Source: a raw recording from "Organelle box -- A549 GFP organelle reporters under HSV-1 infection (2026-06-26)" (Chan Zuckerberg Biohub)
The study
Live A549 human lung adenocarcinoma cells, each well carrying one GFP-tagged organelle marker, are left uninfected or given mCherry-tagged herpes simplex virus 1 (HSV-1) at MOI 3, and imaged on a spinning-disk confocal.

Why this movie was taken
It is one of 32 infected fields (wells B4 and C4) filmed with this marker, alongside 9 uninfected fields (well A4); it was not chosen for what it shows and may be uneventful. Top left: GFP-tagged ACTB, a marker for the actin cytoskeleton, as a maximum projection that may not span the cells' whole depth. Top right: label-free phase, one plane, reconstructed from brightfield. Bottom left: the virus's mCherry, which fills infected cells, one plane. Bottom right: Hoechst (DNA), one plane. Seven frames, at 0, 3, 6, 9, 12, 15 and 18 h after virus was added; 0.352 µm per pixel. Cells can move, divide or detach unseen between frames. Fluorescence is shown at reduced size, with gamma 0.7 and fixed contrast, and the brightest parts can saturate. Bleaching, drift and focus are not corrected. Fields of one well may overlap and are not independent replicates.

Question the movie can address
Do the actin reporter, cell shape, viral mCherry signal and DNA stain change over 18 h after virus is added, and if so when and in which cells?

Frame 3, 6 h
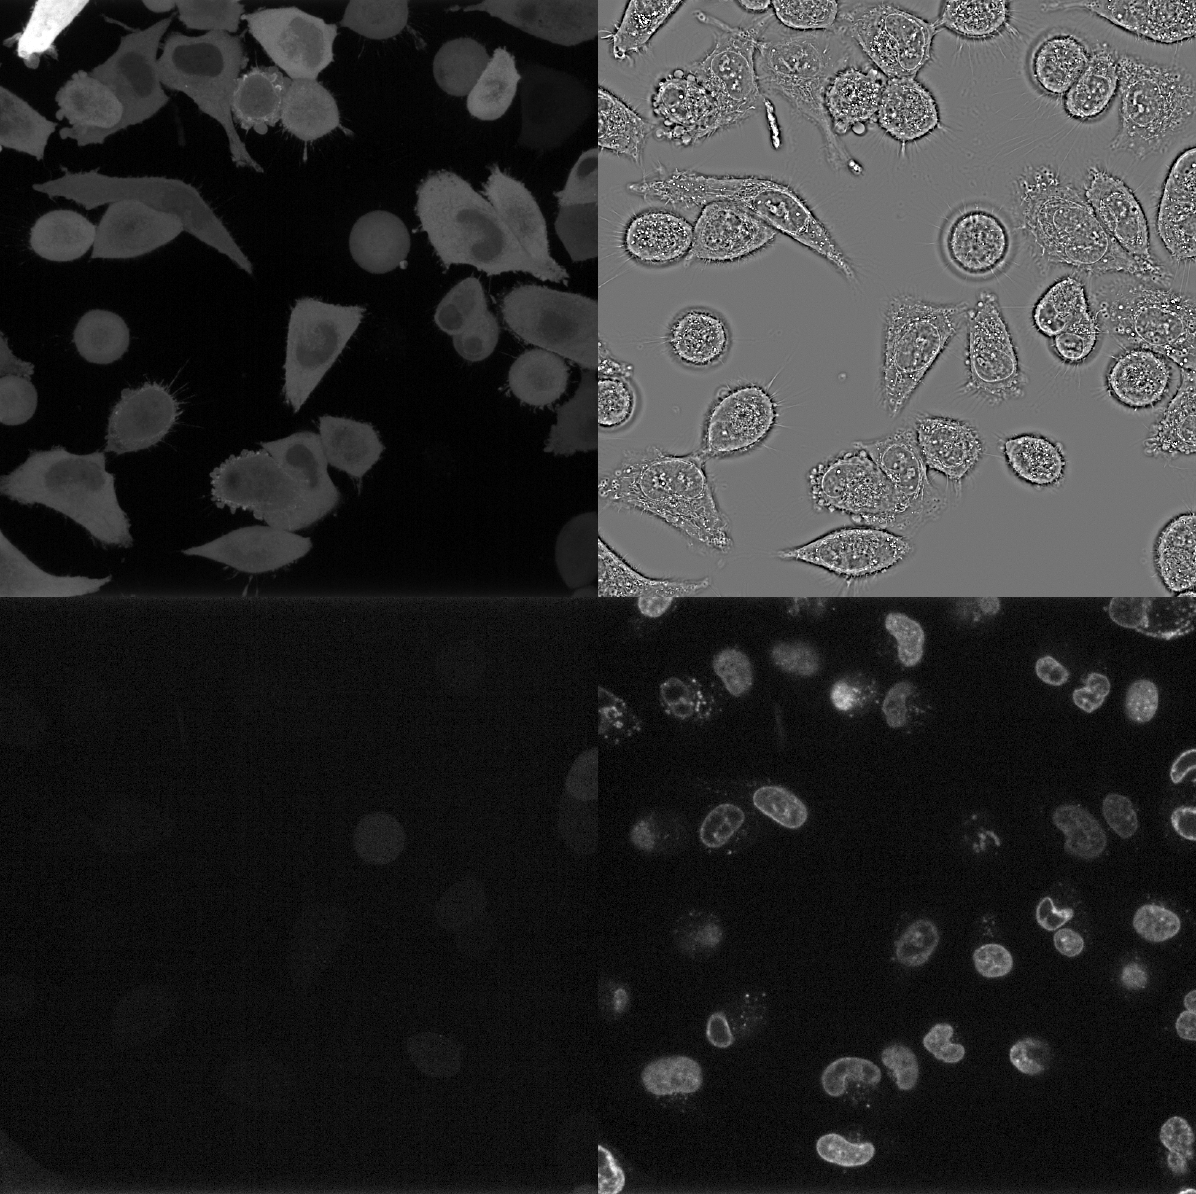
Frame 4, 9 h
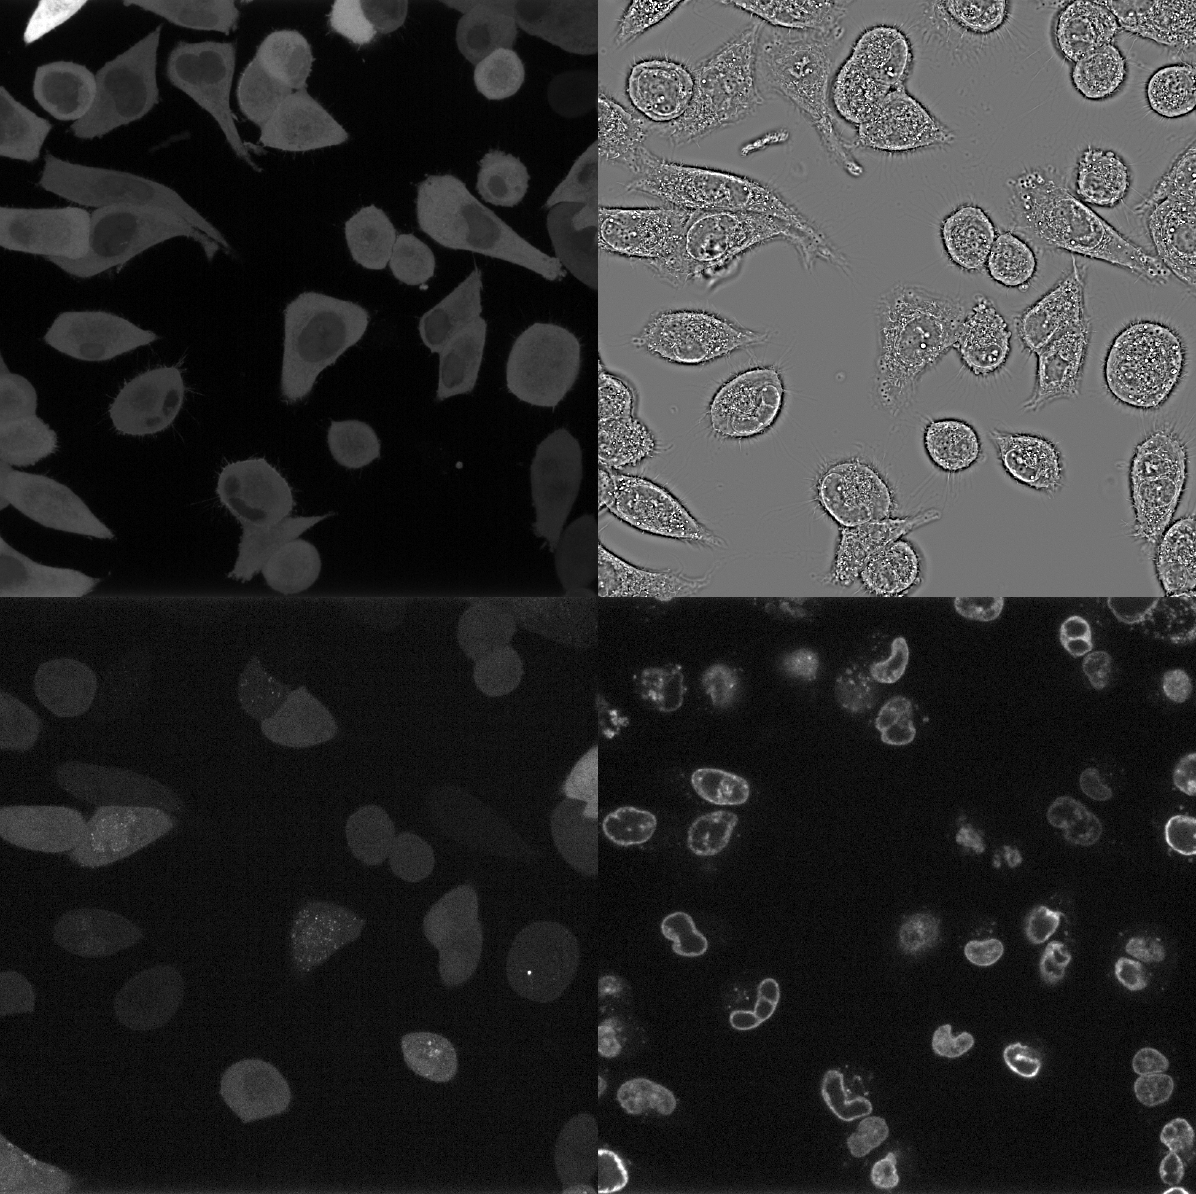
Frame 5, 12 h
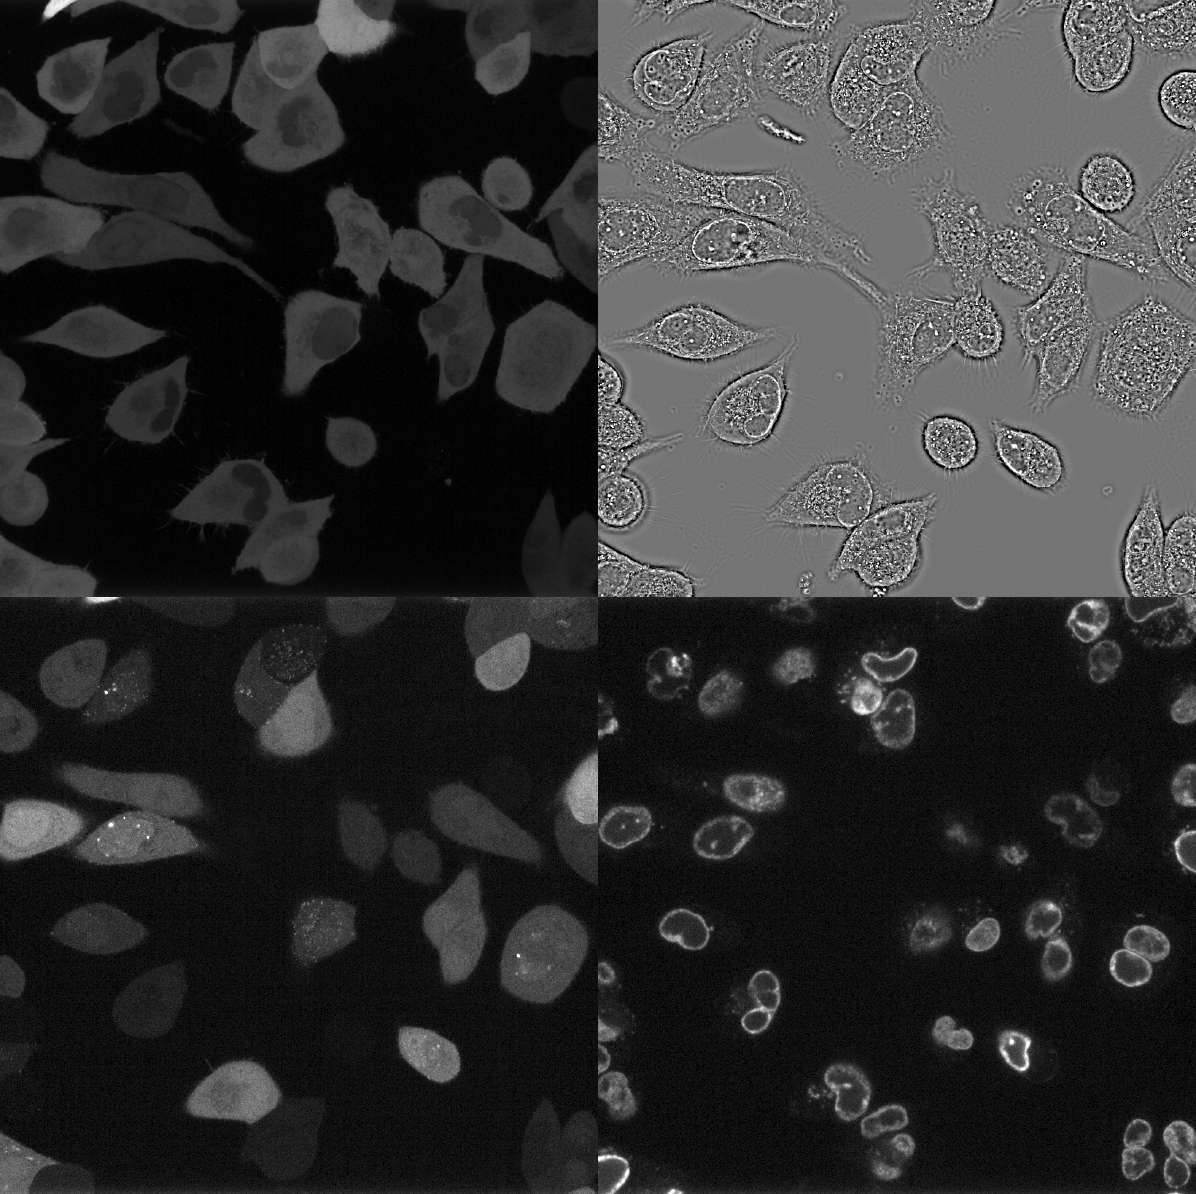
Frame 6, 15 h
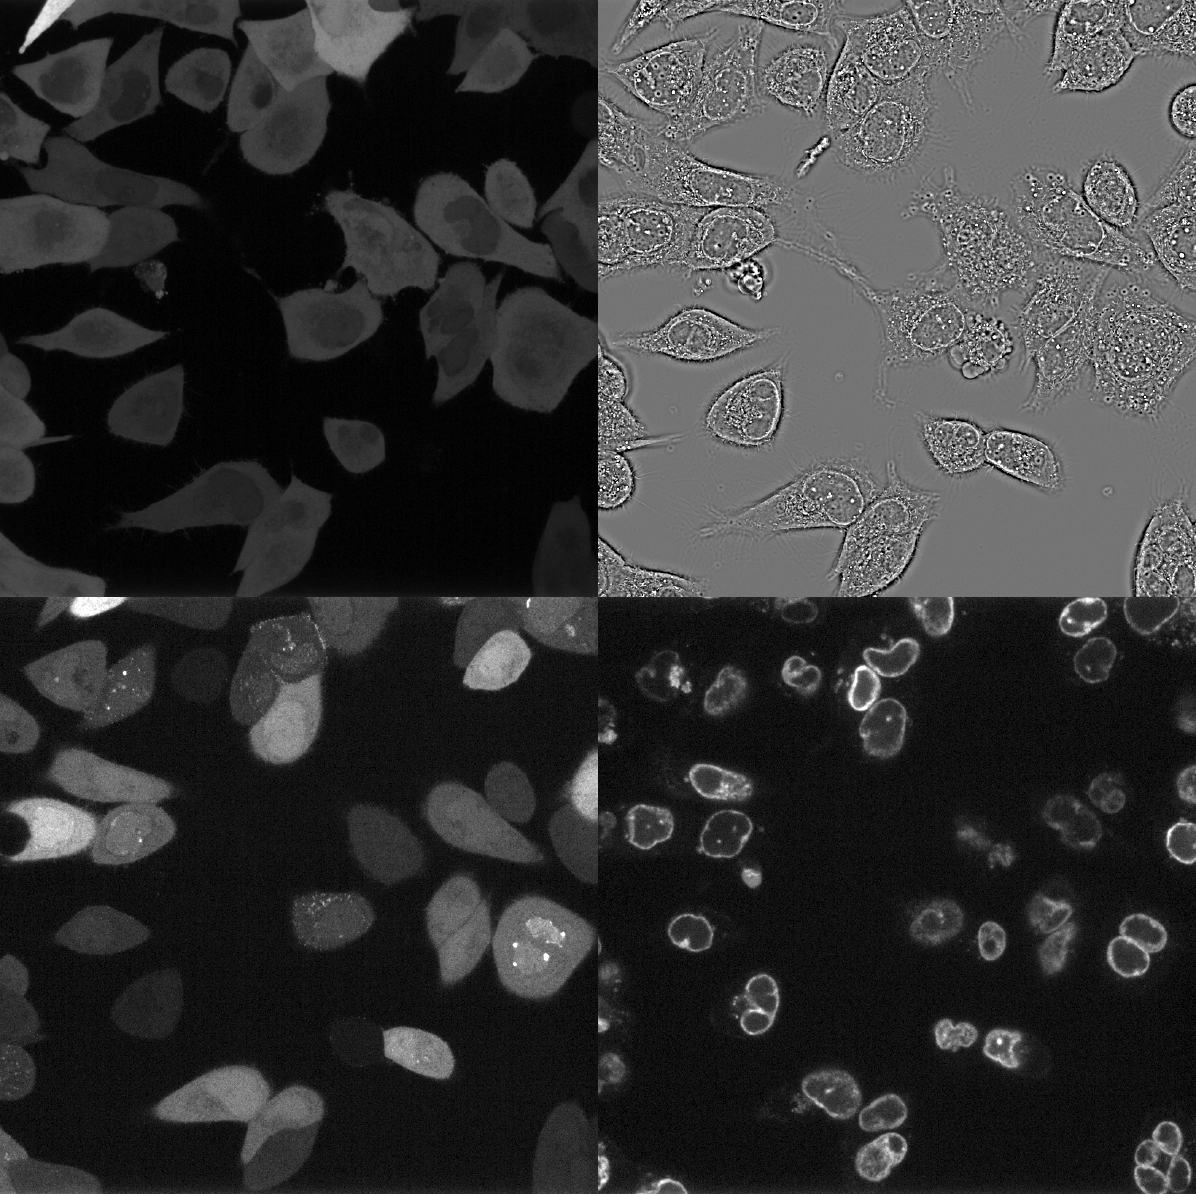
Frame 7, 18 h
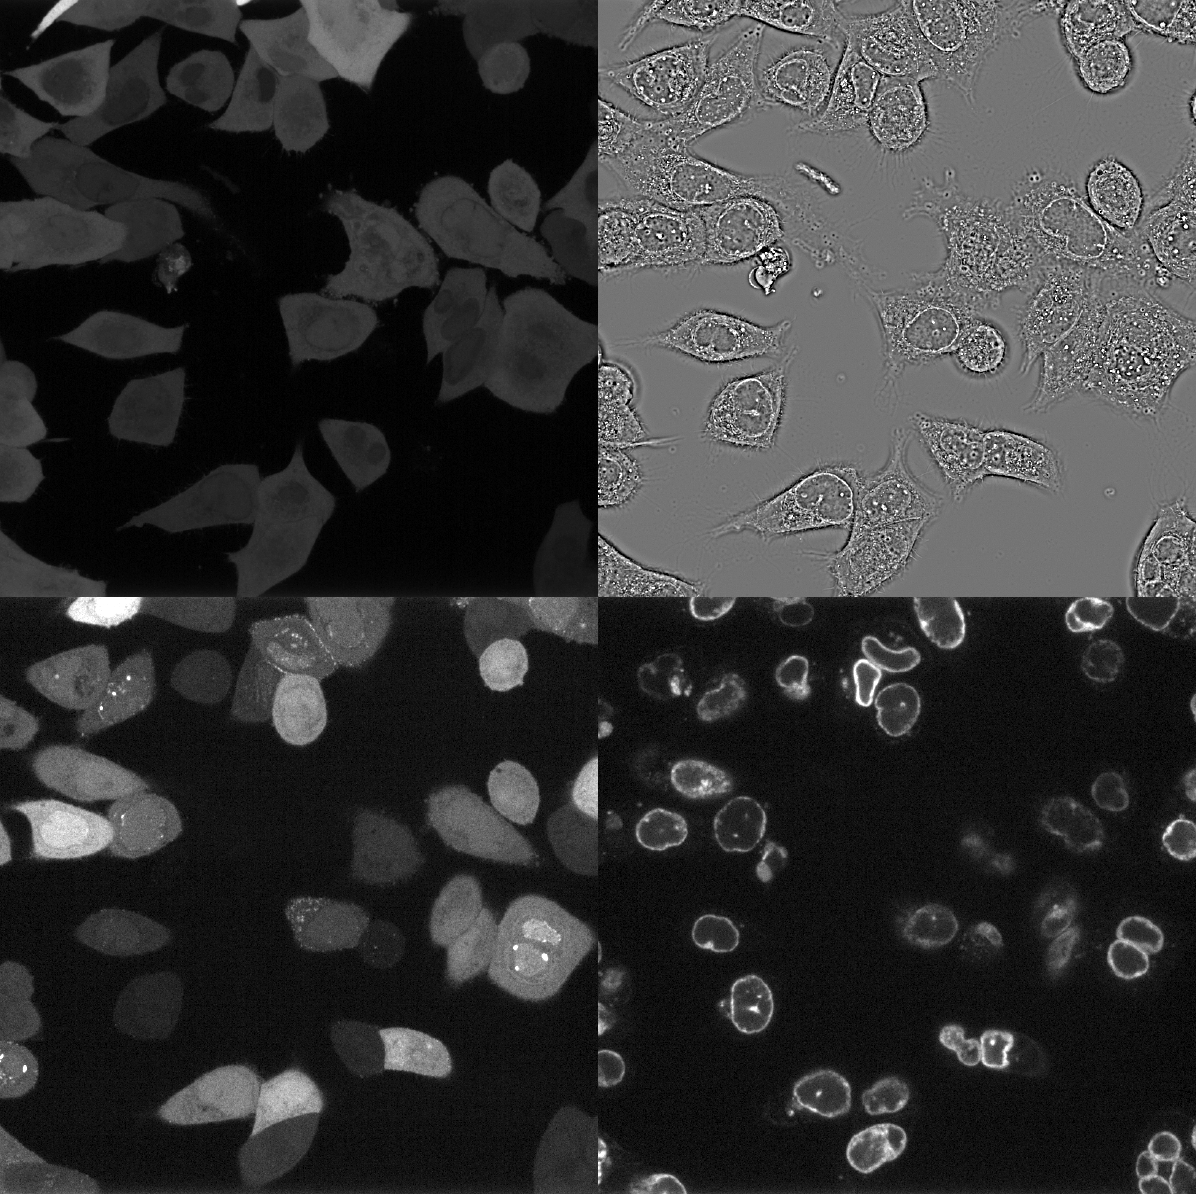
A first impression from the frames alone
ACTB enters nuclei that had excluded it, late and only in some infected cells. Seen: between 15 and 18 h nuclear ACTB rises to nearly the cytoplasmic level, leaving only a thin dark nuclear outline, while other infected nuclei, including both in the binucleate cell, still exclude it. Known: actin monomer is kept low in nuclei by regulated import and export, and HSV-1 remodels the lamina late in infection. Inference: import, failed export or a leakier envelope. The cells are still spread and attached, so this is not simply cell lysis, and it is not tied to the hollow-nucleus state alone. Cell flattening or a change in the cytoplasm above and below the nucleus, summed by the maximum projection, could imitate it.

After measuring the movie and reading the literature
Tagged actin appears inside some herpes-infected nuclei
In 6 hand-measured herpes-infected lung cells from three fields, tagged actin that had been kept out of the nucleus came to nearly match the surrounding cytoplasm between 9 and 18 hours after infection, which was not seen in two uninfected fields, although stacked-up cytoplasm in the flattened images has not been ruled out.

What is missing comes first. The GFP is a maximum projection, no single-plane GFP could be opened, and there is no inert marker, lamin stain or transport perturbation. So a late loss of the dark nuclear area is seen; actin entering the nucleus is inferred; the cause is untested.

Uninfected cells keep ACTB-GFP low over the nucleus throughout (median ratio 0.50 at 18 h). In infected cells I measured 6 clear conversions, chosen by eye, in three fields. In the main field the elongated cell goes from 0.62 to 0.97 and a polygonal cell from 0.69 to 0.98 between 15 and 18 h, the lower spindle from 0.53 to 0.93 between 12 and 18 h, and another cell from 0.63 to 0.92 between 9 and 12 h. One cell in each of two well-C4 fields goes 0.63 to 0.91 and 0.59 to 0.95. Three more cells are partial, including the reader's left-cluster cell. Several infected nuclei did not convert. The reader is right about patchiness, only partly right about the four cells, and the window is wider than 15-18 h.

Projection could have produced some of this. As infected cells round up, the median ratio reaches 0.90 by 6 h, and a loose test passes 11 of 45 early intervals against 6 of 34 late ones. The clear late cells differ in having an edge darker than the interior and, in four of them at 15-18 h, nuclear signal rising while cytoplasm falls. But a dark edge also appears on one unconverted infected nucleus and one uninfected one. With the edge required, the linked test finds 3 of 34 late infected intervals, none of 9 in C_4_4, and 0 of 53 late uninfected (0 of 93 overall): suggestive, about 0.06 by a test that treats intervals as independent. The C_4_4 cell's ratio and rim depend on how the ring is drawn. I put true entry at about 0.8 for the 6 clear cells, and claim no wider group.

Ratios stopping near one suit a failing barrier (about 0.4), but altered actin transport (0.27) or a small GFP fragment (0.13) would also do. mCherry does not move towards equality, which gives no support for a leak. Some nuclei look rounder afterwards, by eye only.

No paper comes with the record. The nearest opened is fixed EM of dilated pores and envelope impairment in HSV-1 infection (PMC6584977). What would be new is a live, cell-by-cell loss of actin exclusion; two key papers on pore gating and envelope breakdown could not be opened. The full GFP stacks in the archive can settle the first question.

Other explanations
1. Projection of cytoplasm over or under the nucleus, or change of nuclear height: about 0.2. It certainly acts early: infected median N/C rises from 0.56 at 0 h to 0.90 at 6 h as cells round, and 11 of 45 early intervals pass the loose test. Against it in the 6 clear cells: edge darker than interior, and nuclear rise with cytoplasmic fall. Not excluded without single planes.
2. Altered actin import/export: about 0.27; fits near-specific effect on actin with mCherry unchanged; no perturbation to test it.
3. Diffusible GFP-bearing fragment of ACTB: about 0.13; no blot.
4. Lysis: small. Converters remain attached in phase and mCherry is roughly kept (polygonal 130 to 130, C_4_11 369 to 363, elongated 173 to 249 in the nucleus or cytoplasm), but cytoplasmic ACTB falls 11-19% at 15-18 h in four clear cells and 23-27% over the longer windows of the other two, some of which is field-wide decline.
5. Mitosis: small; Hoechst rim persists and no condensed chromosomes are seen.
6. Bleaching, gamma, contrast: small; values linearised, and nuclear signal rises while the field median falls (x0.93 in B_4_6).

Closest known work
Nearest opened: PMC6584977 (in part), Wild et al. 2019, fixed electron microscopy of HSV-1-infected Vero cells: dilated nuclear pores and envelope impairment. Same: late damage at the nuclear boundary. Differs: no live cells, no actin entering nuclei, no single-cell timing. Left as new, if entry is real: a live, cell-by-cell loss of ACTB exclusion; the link to pore damage is untested.
- PMC12818678 (in part): HSV-1 nuclei soften and enlarge; passages read do not report actin entry.
- PMC4999551 (in part): HSV-1 mostly leaves LifeAct-GFP-NLS diffuse in fibroblast nuclei (94% of 84 at 8 h, 87% of 93 at 18 h); HCMV induces filaments, with no detected rise in nuclear beta-actin. An NLS probe would not show loss of exclusion.
- PMC5850386 (in part): review of disputed nuclear actin filaments in alphaherpesviruses.
- PMC13757682 (in part): review of HSV-1 nuclear remodelling; nothing on actin entry in the passages returned.
- PMC6694222 (abstract only): importin-9/exportin-6 control of nuclear actin.
- PMC5089780 (abstract only): a baculovirus protein retains Arp2/3 in the nucleus and drives nuclear actin.
- Not openable: PMC2519620 (HSV pore gating) and PMC3393528 (herpesvirus envelope breakdown); either could already contain a protein-leak test.

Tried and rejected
- N/C ratio alone: rejected, since rounding raises it from 3-6 h.
- Unlinked dark-rim classifier: passed 1 to 3 nuclei per infected field in total over all times, missed the elongated cell at 18 h (not segmented), passed one uninfected nucleus, and one or two early infected nuclei that were not inspected. An unconverted infected nucleus also had a strong rim.
- Linked nuclei: strict late hits 3 of 34 infected, 0 of 53 uninfected; loose hits more frequent early (11 of 45) than late (6 of 34). Linking covers only part of the nuclei.
- ACTB-Hoechst pixel correlation: weak and inconsistent (elongated -0.28 to -0.12; polygonal -0.61 to -0.06); not used.
- Single-plane mCherry as leak test: uninformative and not in favour of leak; individual values vary (C_4_4 second cell 1.43 to 2.48; 12 h converter 0.64 at 9 h with a poor mask, 1.46 at 12 h).
- Interior CV: mixed, and merged masks at 15 h; dropped as evidence.
- Nuclear solidity and area per cell: masks merged or failed in several frames; the lobed-to-oval change is by eye only.

